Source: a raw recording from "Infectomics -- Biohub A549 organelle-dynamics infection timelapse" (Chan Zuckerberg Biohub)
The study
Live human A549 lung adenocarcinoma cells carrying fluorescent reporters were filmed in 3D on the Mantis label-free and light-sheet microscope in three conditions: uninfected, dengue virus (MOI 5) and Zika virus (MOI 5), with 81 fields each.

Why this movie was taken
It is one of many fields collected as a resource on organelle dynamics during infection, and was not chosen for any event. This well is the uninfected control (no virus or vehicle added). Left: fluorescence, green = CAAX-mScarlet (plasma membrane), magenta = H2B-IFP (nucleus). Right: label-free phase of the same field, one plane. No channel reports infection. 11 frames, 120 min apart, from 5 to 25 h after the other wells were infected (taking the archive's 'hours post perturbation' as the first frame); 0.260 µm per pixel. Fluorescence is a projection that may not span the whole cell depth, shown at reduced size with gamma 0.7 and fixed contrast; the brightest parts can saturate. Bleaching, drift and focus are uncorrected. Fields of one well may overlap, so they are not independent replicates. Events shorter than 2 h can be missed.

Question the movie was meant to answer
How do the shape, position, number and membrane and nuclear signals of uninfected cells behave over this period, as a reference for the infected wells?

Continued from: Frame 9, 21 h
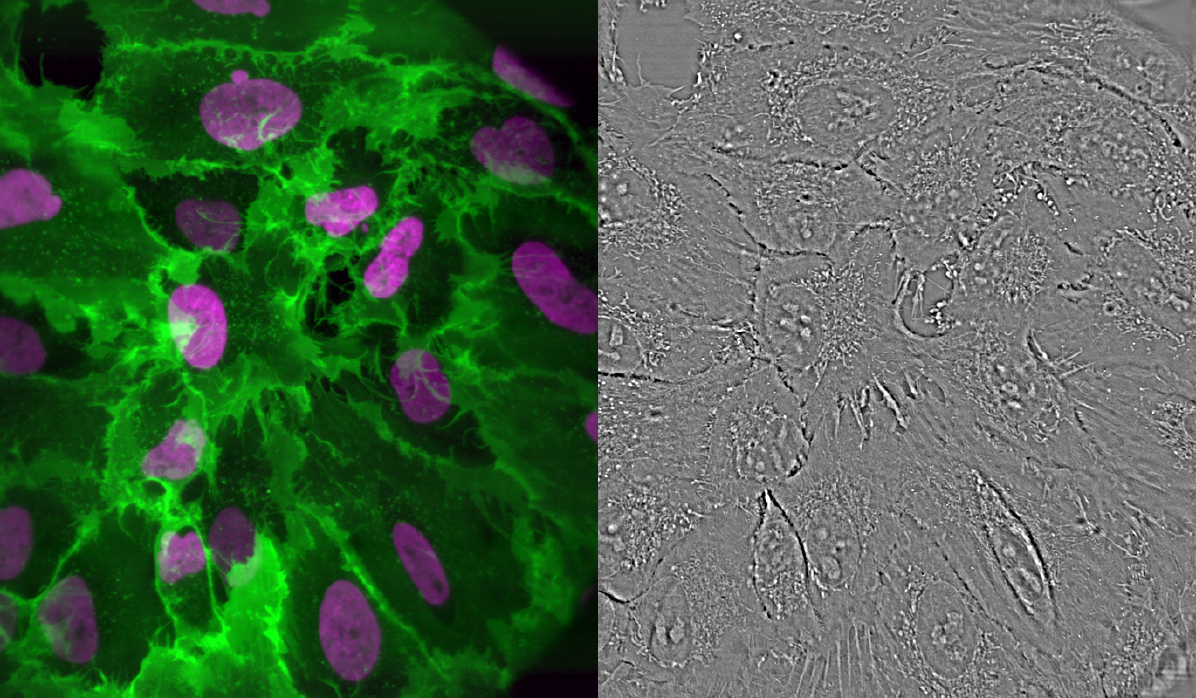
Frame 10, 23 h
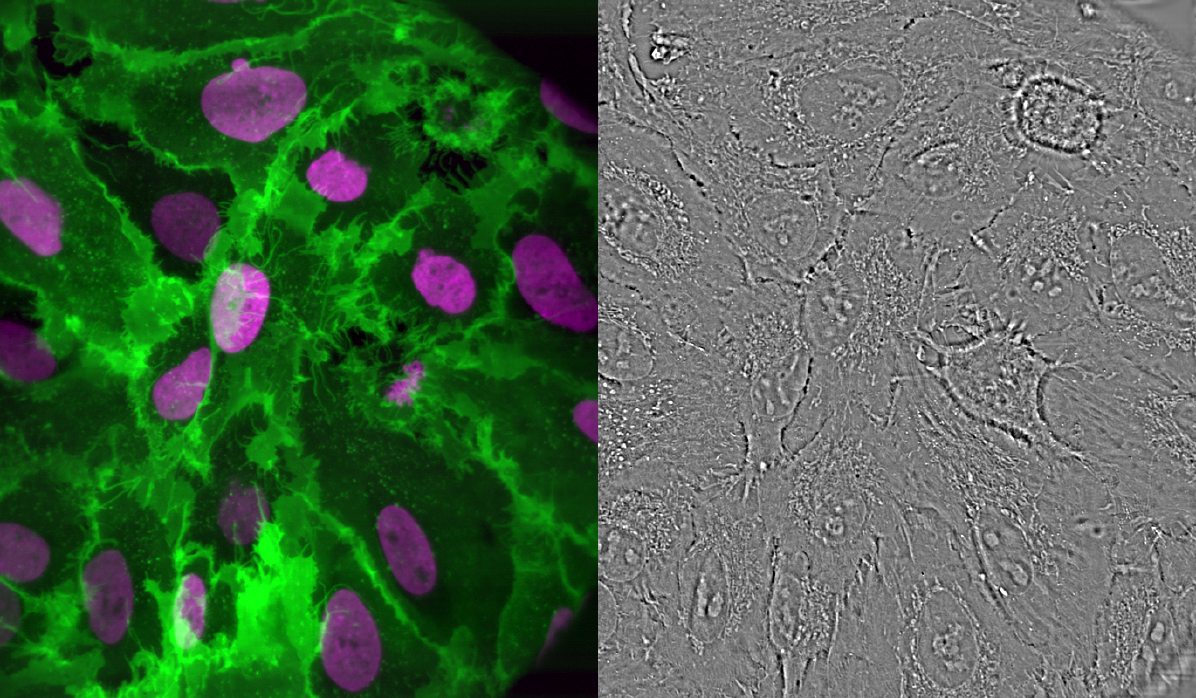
One cell is now caught in mitosis, the first seen directly in this movie, and a second is probably dividing. Below and to the right of the centre, an oval interphase nucleus has become a small, ragged band of condensed H2B, as expected in prometaphase or metaphase. Its cell has pulled in to a concave, thick-edged shape in phase, tethered by strands and fringed with fine CAAX fibres over small gaps. These are probably retraction fibres, which in other work keep rounding cells anchored and guide respreading. At upper right, another cell has rounded up among similar fibres. Its H2B is very faint, perhaps because its chromosomes lie above the projected depth, so its stage is uncertain and early death is possible.

Both pairs of proposed daughters have moved apart. The upper pair's nuclei are rounder, one still knobbed, and their cells have closed the hole beside them. The lower pair's bridge is gone. This strengthens the division reading, so uninfected cells round up and open gaps simply by proliferating.

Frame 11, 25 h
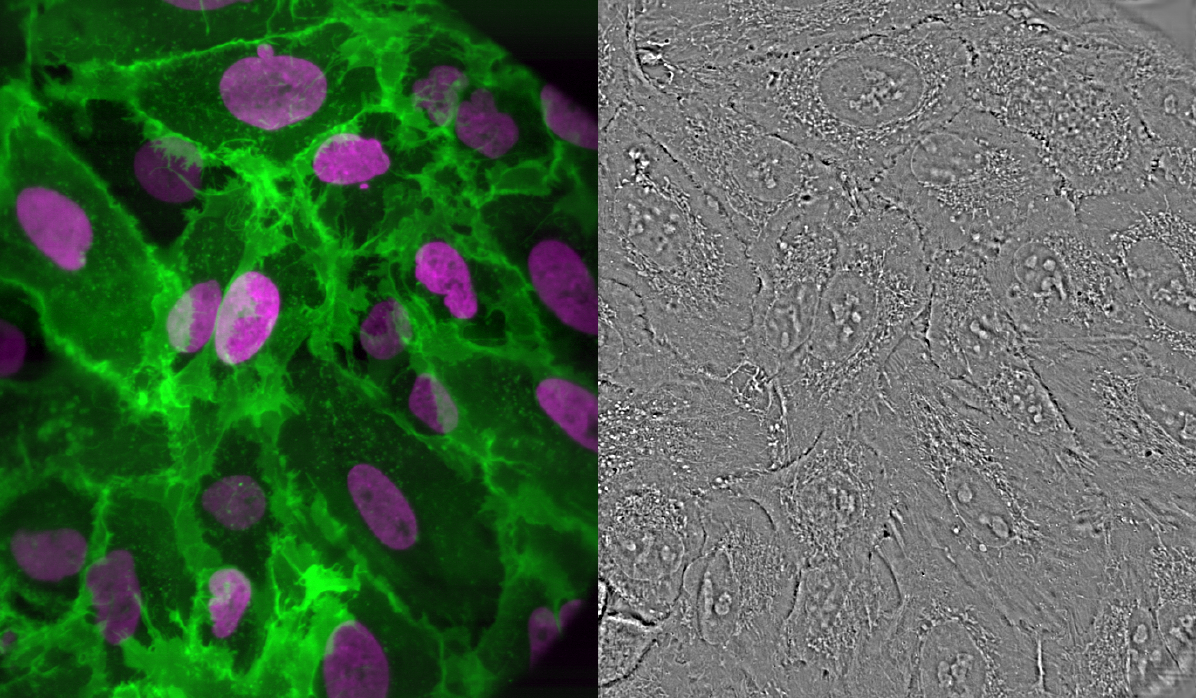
Both cells that had rounded have completed division, and their daughters are already flattening back into the sheet. The condensed H2B band is replaced by two separate, smooth interphase nuclei, each with about half of the H2B their mother had at 21 h, and the faint rounded cell at upper right by a dim pair that is lobed, as its mother's nucleus was. This rules against early death for that cell; its chromosomes were probably above the projected depth. Chromosome separation, nuclear re-formation and most respreading therefore fit within two hours. The fibre-fringed gaps around both mothers have largely closed, probably as daughters re-formed adhesions and extended lamellae.

Neighbours still move: the upper daughter of the 21 h lower pair has come up beside the bright nucleus at the centre. A fringed membrane sheet now lies over the upper part of the dim nucleus below the broad cell, while the bright sheet that touched another dim nucleus near the bottom has drawn back, as expected of mobile overlapping lamellae. One earlier upper daughter has an H2B bud or spot at its edge, probably a micronucleus, while its presumed sister is bent and pinched. The broad cell's bud persists.

About 24 nuclei are now visible, from births plus edge arrivals. Uninfected cells thus crowd, divide, open gaps and carry misshapen nuclei, so none of these alone indicates infection.

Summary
These A549 cells build a sheet by protruding, pulling on contacts and dividing. At 5 h they are flat and loosely joined, with lamellae and spikes facing open substrate. From 7 to 15 h they crawl individually, up to nearly 30 µm in two hours in the clearest tracks, change direction and close some gaps while opening others; a probable division falls between 7 and 9 h, and by 11 h its two nuclei each hold about half the mother's H2B. By 17 h the cells nearly cover the substrate, yet they keep overlapping and pulling apart, and small holes open and close at 19–21 h. CAAX-mScarlet shows bright seams and folds where membranes meet or stack, so its local rise need not mean more reporter. Two further probable divisions appear at 21 h. At 23 h one cell shows condensed chromosomes and another has rounded up; by 25 h each has been replaced by two interphase nuclei in flattening cells. Rounding cells hang on by fine fibres, and respreading helps close the gaps around them. Contact therefore ends neither motility nor proliferation.

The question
The movie answers it partly. Uninfected cells change from a loose sheet (5 h) to a nearly confluent, overlapping one (17–25 h), while individuals move and reverse. Visible nuclei rise from about 12 to 24, but entry and exit at the edges prevent a growth rate. Division is clearest at 23–25 h and probable at 9 and 21 h. Most nuclei stay smooth ovals, though some are budded, lobed or pinched from the first frame on. CAAX becomes concentrated at contacts. H2B varies between cells, and the typical nucleus dims by about a quarter from 5 to 7 h; two other uninfected fields of the well dim by about 20–40% then, so this early drop probably comes from imaging. Bleaching, depth and saturation prevent expression estimates. One field cannot set the normal range or show infection's effect.

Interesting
1. The broad cell's nucleus carries an H2B-positive bud about 3 µm across in every frame from 5 to 25 h, without dividing, while the nucleus spreads from about 335 to 475 µm² at a nearly constant total H2B signal. A stable bleb or attached micronucleus could reflect a local lamina defect (lamin B1 appeared broken at the base of some buds in PMC3206950) or a past segregation error. Persistence is clear, its nature is not. Image lamin B1, DNA and cGAS in 3D.

2. One probable daughter at 21 h has a pinched nucleus and a tiny H2B spot lies nearby, and one nucleus has a bud or spot at its edge at 25 h. This may be chromosome missegregation, inherent to A549 or caused by imaging light. Confidence is low to moderate. Film mitosis every few minutes and compare light doses, with unilluminated fixed controls.

3. Neighbours' lamellae appear to cover nuclei, withdraw and return (13–25 h), and at 15–17 h one such band made the broad cell's nucleus look cleft although its H2B outline stayed convex. This suggests incomplete contact inhibition of locomotion. Confidence is moderate, because a projection cannot give layer order and some patches may be internal membrane. Mix two differently coloured CAAX lines, image in 3D, and test Rac inhibition.

